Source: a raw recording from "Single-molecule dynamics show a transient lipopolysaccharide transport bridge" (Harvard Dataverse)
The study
The authors label one subunit at a time (LptA, B, C, D or E) of the machine that carries LPS from inner to outer membrane, and film single molecules by TIRF in bacteria (inferred to be live Escherichia coli). Fast recordings are for tracking; slower ones are for spot lifetimes.

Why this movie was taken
It is one of several tracking recordings of labelled LptA in cells carrying arabinose-inducible LptC(G153R), a mutant with disrupted binding to LptA. Here it is induced (arabinose concentration unknown); uninduced recordings are the control. Yellow to white: LptA (tag and exact dye unknown; file name says "JFdye"). Blue: cell bodies from one inverted phase-contrast still taken about 32 s earlier, repeated in every frame, possibly offset; it cannot show change. Only the coverslip side of cells is lit. 150 frames, 0.10 s apart, 0 to 15.2 s, the start of a 51 s recording; no stimulus during it. Spot-rich 30.7 µm crop, 0.080 µm per pixel, lightly smoothed, static background subtracted, fixed contrast; no bleach or drift correction. Spots may bleach, blink or leave the lit zone; some may be dye on glass.

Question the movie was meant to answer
How do individual LptA spots behave, in position, movement and persistence, when LptC(G153R) is induced?

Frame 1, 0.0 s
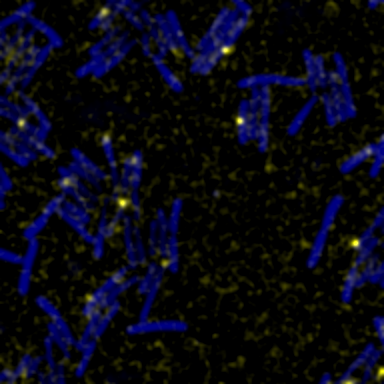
These rod-shaped bacteria, probably live *E. coli*, must keep supplying LPS to their outer membrane. From other work, the inner-membrane ABC transporter LptB2FG extracts LPS and, powered by ATP, pushes it through LptC onto a periplasmic bridge of LptA, which docks on LptD/E in the outer membrane. LptA has no membrane anchor: held between LptC and LptD it should stay nearly still, whereas free in the periplasm it should diffuse fast enough to smear within a 0.1 s frame. Induced LptC(G153R), which binds LptA poorly, probably competes with any normal LptC for places in the transporter. The experiment asks whether LptA then loses its foothold and moves more or stays for shorter times.

At the start, labelled LptA is sparse. About ten compact spots lie on or beside cells, while many cells, including the isolated rod in the close-up, have no clear spot. The sharp spots fit molecules confined during this exposure, so some LptA may still be held; the fainter haze over several clusters could be mobile or out-of-focus LptA, or cell autofluorescence. The bright spot just outside a cell near the isolated rod could be envelope LptA displaced by image offset, or dye on glass. One frame cannot show mobility.

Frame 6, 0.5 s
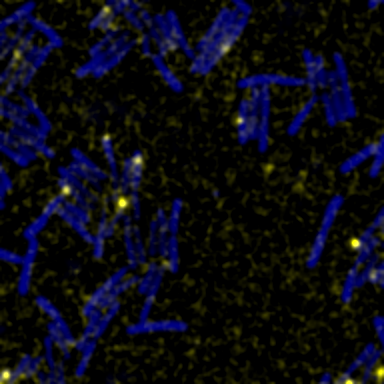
LptA is not behaving as one uniform pool: some molecules stay put while at least one probably travels. Several spots hold position throughout, including those beside the right-hand clusters and one between the central cells, as expected for LptA held at a fixed site. The very bright spot near the isolated rod also stays still, but dye stuck to glass would too.

In a cell of the left-central cluster, a hazy spot sharpens by 0.2 s and shifts roughly 0.5 µm by 0.5 s while its neighbours stay put, so stage drift is not the cause. If it is one molecule, this is slower than expected for free periplasmic LptA and nearer to an inner-membrane protein's pace. It could be riding on LptC-containing transporter not yet bridged to LptD, but two overlapping molecules are possible.

The spot in the left-edge cluster is gone by 0.1 s, through release into fast diffusion, blinking or bleaching. New spots emerge at the lower left and in the right-hand cluster, through capture or dye recovery. Nothing here yet ties this to LptC(G153R).

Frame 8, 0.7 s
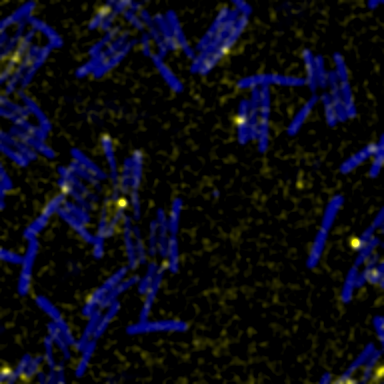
LptA is mostly staying put: over these 0.2 s the spots in the left-central cluster, between the central cells and beside the right-hand clusters hold position, so each is confined over several exposures, as expected if it is bridge-bound. Adhering dye could still explain the brightest two.

The clearest change is at the end of a central cell, where a spot present at 0.5 and 0.6 s is nearly gone by 0.7 s. LptA could have let go and diffused too fast to image, as weak binding by LptC(G153R) might favour, but one bleached or blinking dye would also vanish within a frame. The left-central spot dims in place, which shows no departure.

The lower-left spot drifts perhaps 0.3 µm along its cluster, too little and too briefly to call diffusion. The isolated rod still captures no lasting LptA; the faint specks around it flicker equally off cells, so they are background.

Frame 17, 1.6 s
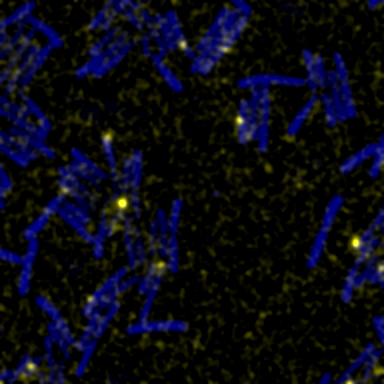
LptA keeps showing two behaviours in these cells. Five sites hold a spot within about one spot width throughout: beside the right-hand and upper T-shaped clusters, between the central cells, in the upper diagonal bundle and at the tip of a thin cell. Attachment to a bridge would hold LptA this way, though the steadiest, brightest two could still be dye on glass.

Elsewhere LptA travels or comes and goes. In an upper cluster, a spot condenses at 0.9 s and creeps roughly 0.6 to 0.9 µm toward a cell end by 1.6 s. A molecule in the right-hand cluster, lit since 0.4 s, moves about 0.8 µm between 0.7 and 1.0 s. Both could be LptA held by a partner that is itself still diffusing in a membrane. Spots in two upper-left clusters vanish by 1.0 and 1.2 s, through release or bleaching, while the left-central spot fades at 1.0 s and relights by 1.3 s in nearly the same place.

At the central cell junction, signal peaks at about 1.0 s, nearly fades by 1.2 s and returns by 1.3 s, by 1.6 s shifted about 0.4 µm. Blinking or exchange of molecules could do this, so fading alone is poor evidence for release. This induced recording alone cannot assign any of it to LptC(G153R).

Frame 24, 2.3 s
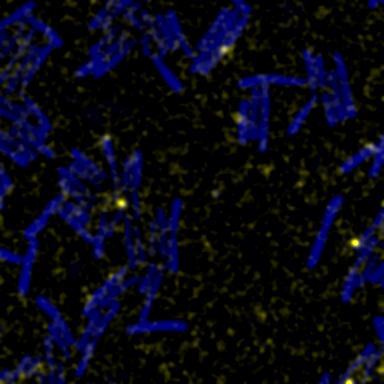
LptA is being lost from several sites while others keep theirs. In the upper cluster, the molecule that crept to a cell end stays there until 1.7 s, dims at 1.8 s and is gone by 2.0 s. The lower-left spot keeps moving along its cluster, roughly 0.5 µm in 0.6 s, before vanishing between 2.2 and 2.3 s. Such slow travel again fits LptA carried by something in a membrane, perhaps a transporter not yet bridged to LptD. Either loss could be release into fast diffusion, as weak LptC(G153R) binding might favour, or bleaching.

The central junction argues for caution: its spot disappears at 1.7 s, reappears at nearly the same place at 2.1 s and fades again by 2.3 s. A held LptA with a blinking dye explains this most simply, though rebinding at that site is possible. At the T-shaped cluster, LptA dims abruptly after 1.6 s but stays put, so part of its signal was lost without a visible departure.

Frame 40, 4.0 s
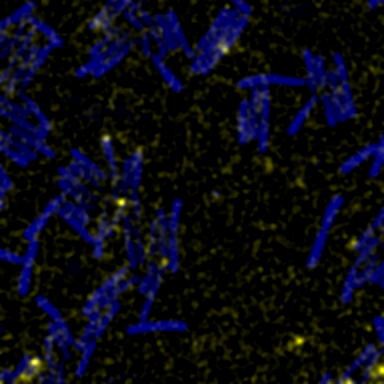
LptA's signal is still being lost at held sites and appearing at new ones, but the two largest losses do not look like LptA leaving. Between the central cells, a spot that had been as bright as any drops by at least 40% at 2.4 s and then flickers around the lower level in the same place. The spot beside the right-hand cluster stays bright and fixed until 3.5 s, drops at 3.6 s, and leaves a faint remnant in almost the same place. Losing one of several co-located molecules would do this, as would a dimmed dye; adhering dye remains possible.

LptA may meanwhile be captured at the lower left, where a compact spot emerges around 3.2 s close to where the travelling molecule faded, and stays within roughly 0.3 µm to 4.0 s. It jitters more from exposure to exposure than fixed spots of similar brightness, so its partner is probably still mobile. In the upper-left cluster, a hazy spot sharpens by 3.7 s and blurs again by 4.0 s, suggesting weak confinement or movement in depth. The T-shaped cluster's remaining spot fades in place by about 3.3 s, then flickers at 3.9 s. The central junction lights up again at 3.9 s, reinforcing blinking or rebinding there.

Spots flashing on bare glass at 2.9 and 4.0 s make brief appearances on cells weak evidence for LptA binding.

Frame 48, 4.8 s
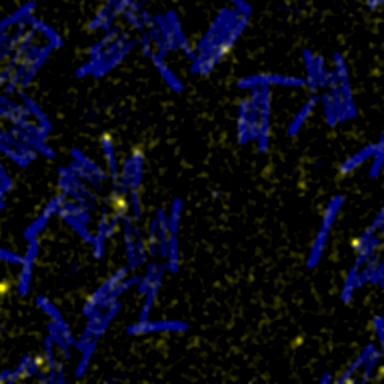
LptA at several cell-associated sites stays confined, and one apparent loss now looks reversible. Beside the right-hand cluster, the faint remnant brightens again from 4.5 s and is sharp by 4.8 s in nearly the same place. A dye flickering on a stationary molecule explains this most simply, making permanent bleaching or LptA departure less likely, though replacement by another molecule would look similar.

At a cell end next to the thin cell, hazy signal condenses by 4.4 s and stays there to 4.8 s, perhaps LptA captured at a bridge or a dye recovering. The lower-left molecule creeps about 0.3 µm and dims, too small a shift to separate slow membrane-coupled motion from overlapping spots. The central junction goes dark by 4.3 s.

The glass spot I called a flash at 4.0 s persists, almost fixed, to 4.8 s, so neither stillness nor near-second persistence alone proves LptA is bridge-bound.

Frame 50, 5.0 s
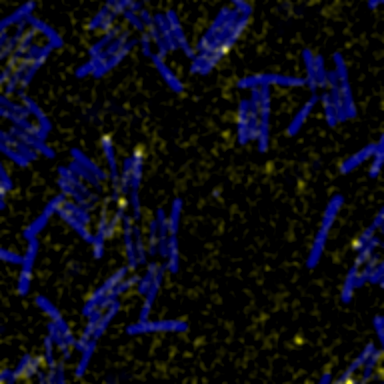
LptA stays held at most long-lived sites, while two others lose their compact signal within one or two exposures. The lower-left molecule is sharp at 4.8 s, but by 4.9 s only hazy signal remains along its cluster, and still does at 5.0 s. LptA released from its partner would blur this way as it diffuses through the periplasm, which weak LptC(G153R) binding might favour. Bleaching that uncovers haze already there would look much the same.

At the left edge, the brightest spot holds through 4.9 s and is gone at 5.0 s. One dye switching off would do this, as would release; the spot lies off any visible cell and at the crop boundary, so adhering dye or a small step out of view is also possible.

Spots at the thin cell's tip, the neighbouring cell end, between the central cells, in the diagonal bundle and beside the right-hand cluster keep their places despite flickering. The off-cell spot persists too.

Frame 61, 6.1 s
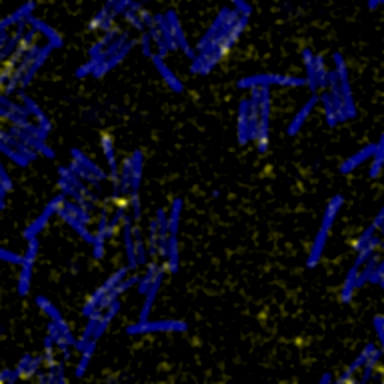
LptA keeps exchanging between visible and invisible states at fixed sites, and several of these changes look like dye blinking. Between the central cells, the spot dims to about half for one exposure at 5.4 s and is fully bright again in the same place at 5.5 s, a flicker no deeper than others it has shown, as a held LptA with an unsteady dye would give. The lower-left signal sharpens again at 5.2 s and lasts until about 5.5 s, which weakens my earlier suggestion that this LptA had been released.

The clearest loss is at the cell end next to the thin cell: the spot blurs at 5.4 s and is gone by 5.5 s without returning, so LptA may have let go, or its dye bleached. In the upper cluster, the cell end that lost its LptA at about 1.9 s lights again from 5.2 to 5.6 s. At a cell end in the T-shaped cluster, a spot emerges at 5.5 s and holds position to 6.1 s, perhaps LptA captured there or a recovering dye. A spot on bare glass about 2 µm beyond that cell also flares at 5.5 s, so capture is not secure.

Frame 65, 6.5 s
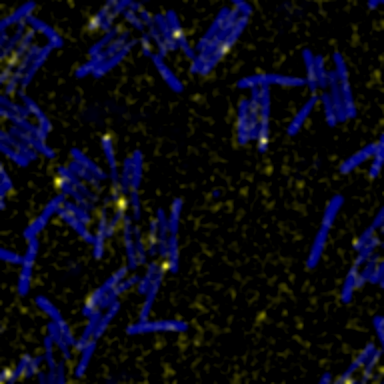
LptA lights up at three cell-associated sites and then holds still, as it would if captured, though a recovering dye would look the same. The central junction, barely visible at 6.1 s, brightens by 6.2 s and stays within about a spot width to 6.5 s. Its repeated returns point to a lasting site holding a blinking LptA, or one that rebinds. At the edge of the left-central cluster, a spot turns bright at 6.4 s. Another emerges in an upper-cluster cell at 6.4 s and sharpens by 6.5 s; two exposures are too few to establish binding.

LptA beside the right-hand cluster dims sharply in place from 6.3 to 6.4 s, again without visible departure. An off-cell spot, bright to 6.4 s, disappears by 6.5 s, so single-exposure loss needs no release from LptC or LptD. The T-shaped cluster's cell-end spot now lasts about a second without moving, making confinement there more likely.

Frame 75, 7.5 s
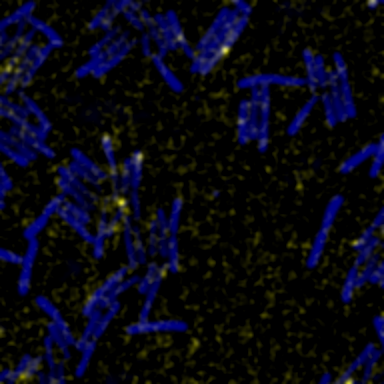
LptA keeps its place at a few sites and is lost from others, and one earlier loss may have been only temporary. Between the central cells and in the diagonal bundle, spots hold position throughout despite flickering, as bridge-bound LptA would. At the T-shaped cluster's cell end, the spot that had lasted about a second is gone by 6.7 s and does not clearly return. LptA released from its partner would vanish this way, but so would a bleached dye.

At the cell end next to the thin cell, signal reappears at 7.5 s where LptA was lost two seconds earlier. This weakens my reading of that loss as lasting release or bleaching: the dye may have recovered, or another LptA been captured.

The central junction goes dark at 7.0 s and relights, broader, by 7.3 s, again fitting blinking or rebinding. In the upper cluster, LptA dims while shifting roughly 0.3 to 0.4 µm, too little to establish diffusion.

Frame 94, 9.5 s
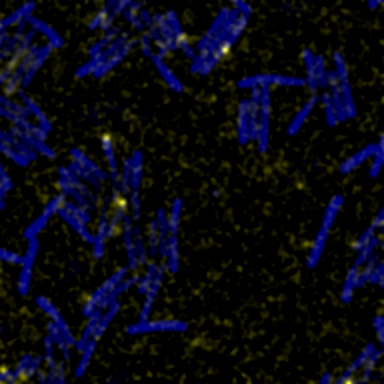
LptA returns in full to one long-dim site, while its most durable sites stay held. At the T-shaped cluster's edge, where the signal had sunk to near background, a spot lights at 8.8 s as brightly as at the start, in the same place, and is gone again by 9.2 s. A held LptA whose dye recovers for a moment would do this; brief rebinding at a lasting bridge site would look the same.

Between the central cells, in the diagonal bundle and at the thin cell's tip, spots flicker without leaving, though the brightest could still be adhering dye. The upper-cluster spot, lit since 6.4 s, now also keeps its place. In an upper-left cluster a molecule creeps about 0.6 µm along its cell from 9.0 to 9.5 s, again slow enough for LptA carried by something in a membrane.

At the cell end next to the thin cell, the recovered signal is lost at 8.2 s apart from a flicker, suggesting blinking or repeated capture and release. The central junction peaks near 7.8 s, is dark by 8.1 s and relights briefly at 8.4 s. At a cell end in the left cluster, a spot seen from 7.9 to 8.4 s is gone by 8.5 s, perhaps a brief LptA docking. In the left-edge bundle, compact signal gives way by 9.5 s to haze along a cell, possibly LptA moving through the periplasm.

Near the isolated rod, off-cell signal brightens around 8.6 s, stays fixed and dims by 9.5 s, so a similar episode on a cell cannot by itself measure LptA binding.

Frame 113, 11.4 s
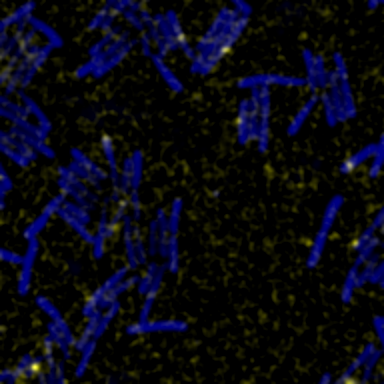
LptA's most durable site, between the central cells, is now losing its signal. The spot flickers between full and about half brightness until 11.2 s, then weakens and is barely visible at 11.4 s, all in place. Release, bleaching, blinking or loss of one of several co-located molecules is possible. LptA in the diagonal bundle, at the thin cell's tip and in the upper cluster stays confined; the upper-cluster spot has now kept its place for about five seconds.

A lower-left molecule appears at 10.5 s and is bright to 11.4 s, but wanders within roughly 0.4 µm, suggesting capture by a partner that is itself still mobile, or dye recovery there. Signal also emerges at the T-shaped cluster's edge from about 11.2 s, after a one-exposure flash at 10.3 s, and flickers beside the right-hand cluster, where returns near the earlier site again favour blinking or rebinding. LptA at a right-edge cell end flickers at 10.8 to 10.9 s and brightens from 11.2 to 11.4 s, still too briefly to establish binding. None of these changes shows LptA travelling far, and a weakened LptC(G153R) foothold cannot be judged from this induced recording alone.

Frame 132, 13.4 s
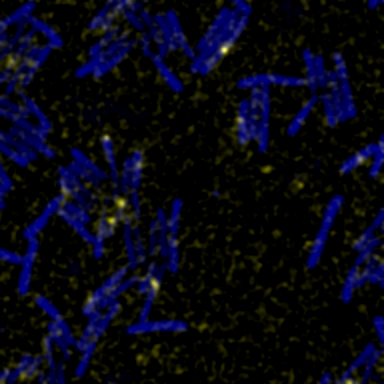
LptA regains compact signal at several earlier sites, and one cell now shows two molecules at once. In the right-edge cell, one LptA stays near the cell end; from 12.4 s a second appears 0.9 to 1.3 µm along the cell, and by 12.6 to 13.1 s both are lit together in several exposures before the one at the end fades. This is a second LptA lighting up and the first going dark, with no sign of one molecule having moved.

Between the central cells, signal is almost absent to 12.1 s and recovers from 12.2 s; a second spot about 2 µm away stands out from 12.5 s. The near-loss there was therefore not lasting darkness, favouring blinking or rebinding. The left-central spot also relights at about 12.4 s and holds its place. Conversely, the upper-cluster spot, fixed since 6.4 s, goes dark at 11.8 s, through release or bleaching.

At the cell end next to the thin cell, LptA lights again at 12.2 s and creeps about 0.6 µm away from the tip before fading at 13.2 s. A site on the thin cell below the central junction, about 1.5 µm from where the junction spot flickered, lights from 13.0 s. The lower-left molecule stays bright to 12.1 s and is gone by 12.4 s. LptA in the diagonal bundle stays put, but a recurrent off-cell spot near the isolated rod flickers in place too.

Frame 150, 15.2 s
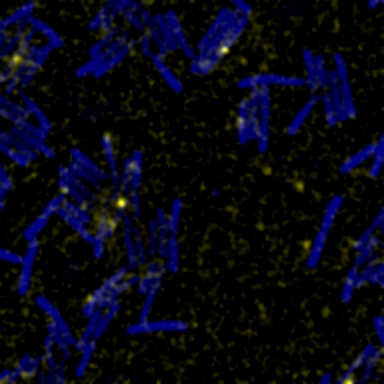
LptA stays confined at its most durable sites to the end of this segment, while neighbouring sites switch off independently. Of the two spots between the central cells, the upper keeps its brightness and place to 15.2 s, while the lower is bright to 14.4 s, weak by 14.7 s, relights at 15.0 s and ends as haze, more like an unsteady dye than a clean release. In the diagonal bundle, LptA again flickers without leaving.

Some LptA moves before it is lost. At the cell end next to the thin cell, a spot bright from 13.5 to 13.7 s shifts about 0.5 µm farther into the cell by 14.0 s and is gone by 14.1 s. In a lower-central cell, a spot appears at 13.5 s, shifts about 0.5 µm by 13.7 s, dims, and is bright again from 14.2 s before disappearing at 15.0 s. Such slow travel fits LptA carried by a membrane partner, though overlapping molecules remain possible. The remaining right-edge molecule fades by 13.7 s. The site below the central junction dips at 13.7 s but stays lit to 14.3 s.

The upper-cluster cell end lights once more at 14.6 to 14.8 s after nearly three seconds of darkness, fitting blinking or rebinding. Upper-left LptA condenses from haze from 13.9 s, perhaps through capture.

Overall, this induced recording shows fixed, slowly wandering and hazy LptA side by side, but whether LptC(G153R) weakened its hold requires the uninduced comparison.

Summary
From other work, LptB2FG pushes LPS through LptC onto an LptA bridge ending at LptD/E. LptA held at both ends should stay still; free LptA should blur within one exposure. Here sparse labelled LptA shows both fixed and slowly wandering spots. Spots in the diagonal bundle, between the central cells and at the thin cell's tip occupied the same places to about 0.1 µm at 0.0, 2.3, 5.0, 9.5 and 15.2 s, with dimming between, including a near-loss between the central cells from 11.4 to 12.1 s.

Other sites turned over. Beside the right-hand cluster, signal dropped at 3.6 s, recovered by 4.8 s and was faint at 9.5 s. The T-shaped cluster's edge was bright to 1.6 s, near background by 3.3 s with flickers afterwards, fully bright again at 8.8–9.1 s and partly lit from 11.2 s. Loss and relighting in place fit blinking, or release and rebinding. Other spots crept 0.5–1 µm over roughly a second (upper cluster 0.9–1.7 s, lower left 1.3–2.3 s, cell end next to the thin cell 12.2–14.0 s). One cell in the diagonal bundle also glowed along its whole length, several times brighter than its neighbours, throughout: fast LptA, or that cell's own dye or autofluorescence.

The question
The movie answers this partly. With LptC(G153R) induced, about three quarters of tracked spot time comes from LptA that stays put, but about half of the separate cell-associated tracks lasting 0.6 s or more (18 to 20 of 38) wander, at roughly 0.07 µm²/s. None of the few off-cell spots did, so this is movement in cells, although overlapping molecules may mimic some of it. Persistence ranges from one or two exposures to repeated appearance at one site through 15 s. The mutant has not visibly abolished confined LptA, but stillness does not prove an intact bridge: normal LptC may be present, LptA also binds LptD by its other end (PMC5575297), and membrane proteins in *E. coli* can be confined anyway (FepA to about 0.18 µm, TonB to 0.27 µm radius; PMC5147803). Some fixed spots may be dye on glass. Fast, free LptA would be missed as haze, so the mobile fraction is unknown. Unbound LptA may also be removed, since LptA is degraded when the bridge is not assembled (PMC8727689).

In two recordings inferred to be uninduced, judged the same way, 14 of 55 and 14 of 66 cell-associated tracks wandered, against 18 of 38 here and 35 of 110 in another induced recording. The direction suits a weakened hold, but spots in the control cells are more crowded, recordings are few, the dates of at least some differ, and the difference depends on the threshold, so it is not established. Blinking and off-cell spots (4.0–6.4 s) prevent reading persistence as binding time.

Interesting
1. LptA signal returns to earlier sites after seconds of darkness, as at the T-shaped cluster's edge at 8.8 s and the upper-cluster cell end at 14.6 s. A lasting transporter or bridge site might be refilled by new LptA, but a blinking dye is at least as likely. Fixed cells imaged identically would measure blinking; two-colour imaging with LptB or LptD would show whether a site persists while LptA is dark.

2. Several recurrent LptA spots lie at cell ends, notably the thin cell's tip and its neighbour (5.0 s). LptA might be held longer near poles, but confidence is low because there are few cells. Mapping many tracks onto simultaneous cell outlines, against randomised positions, would test this.

3. The slowly travelling spots may be LptA on transporters not yet joined to LptD, or LptA held only by a mobile outer-membrane partner. That cell-associated spots move is fairly secure; what carries them is a guess. Two-colour tracking with LptC or LptD would test co-movement, and LptD depletion should increase such tracks if the first idea is right.

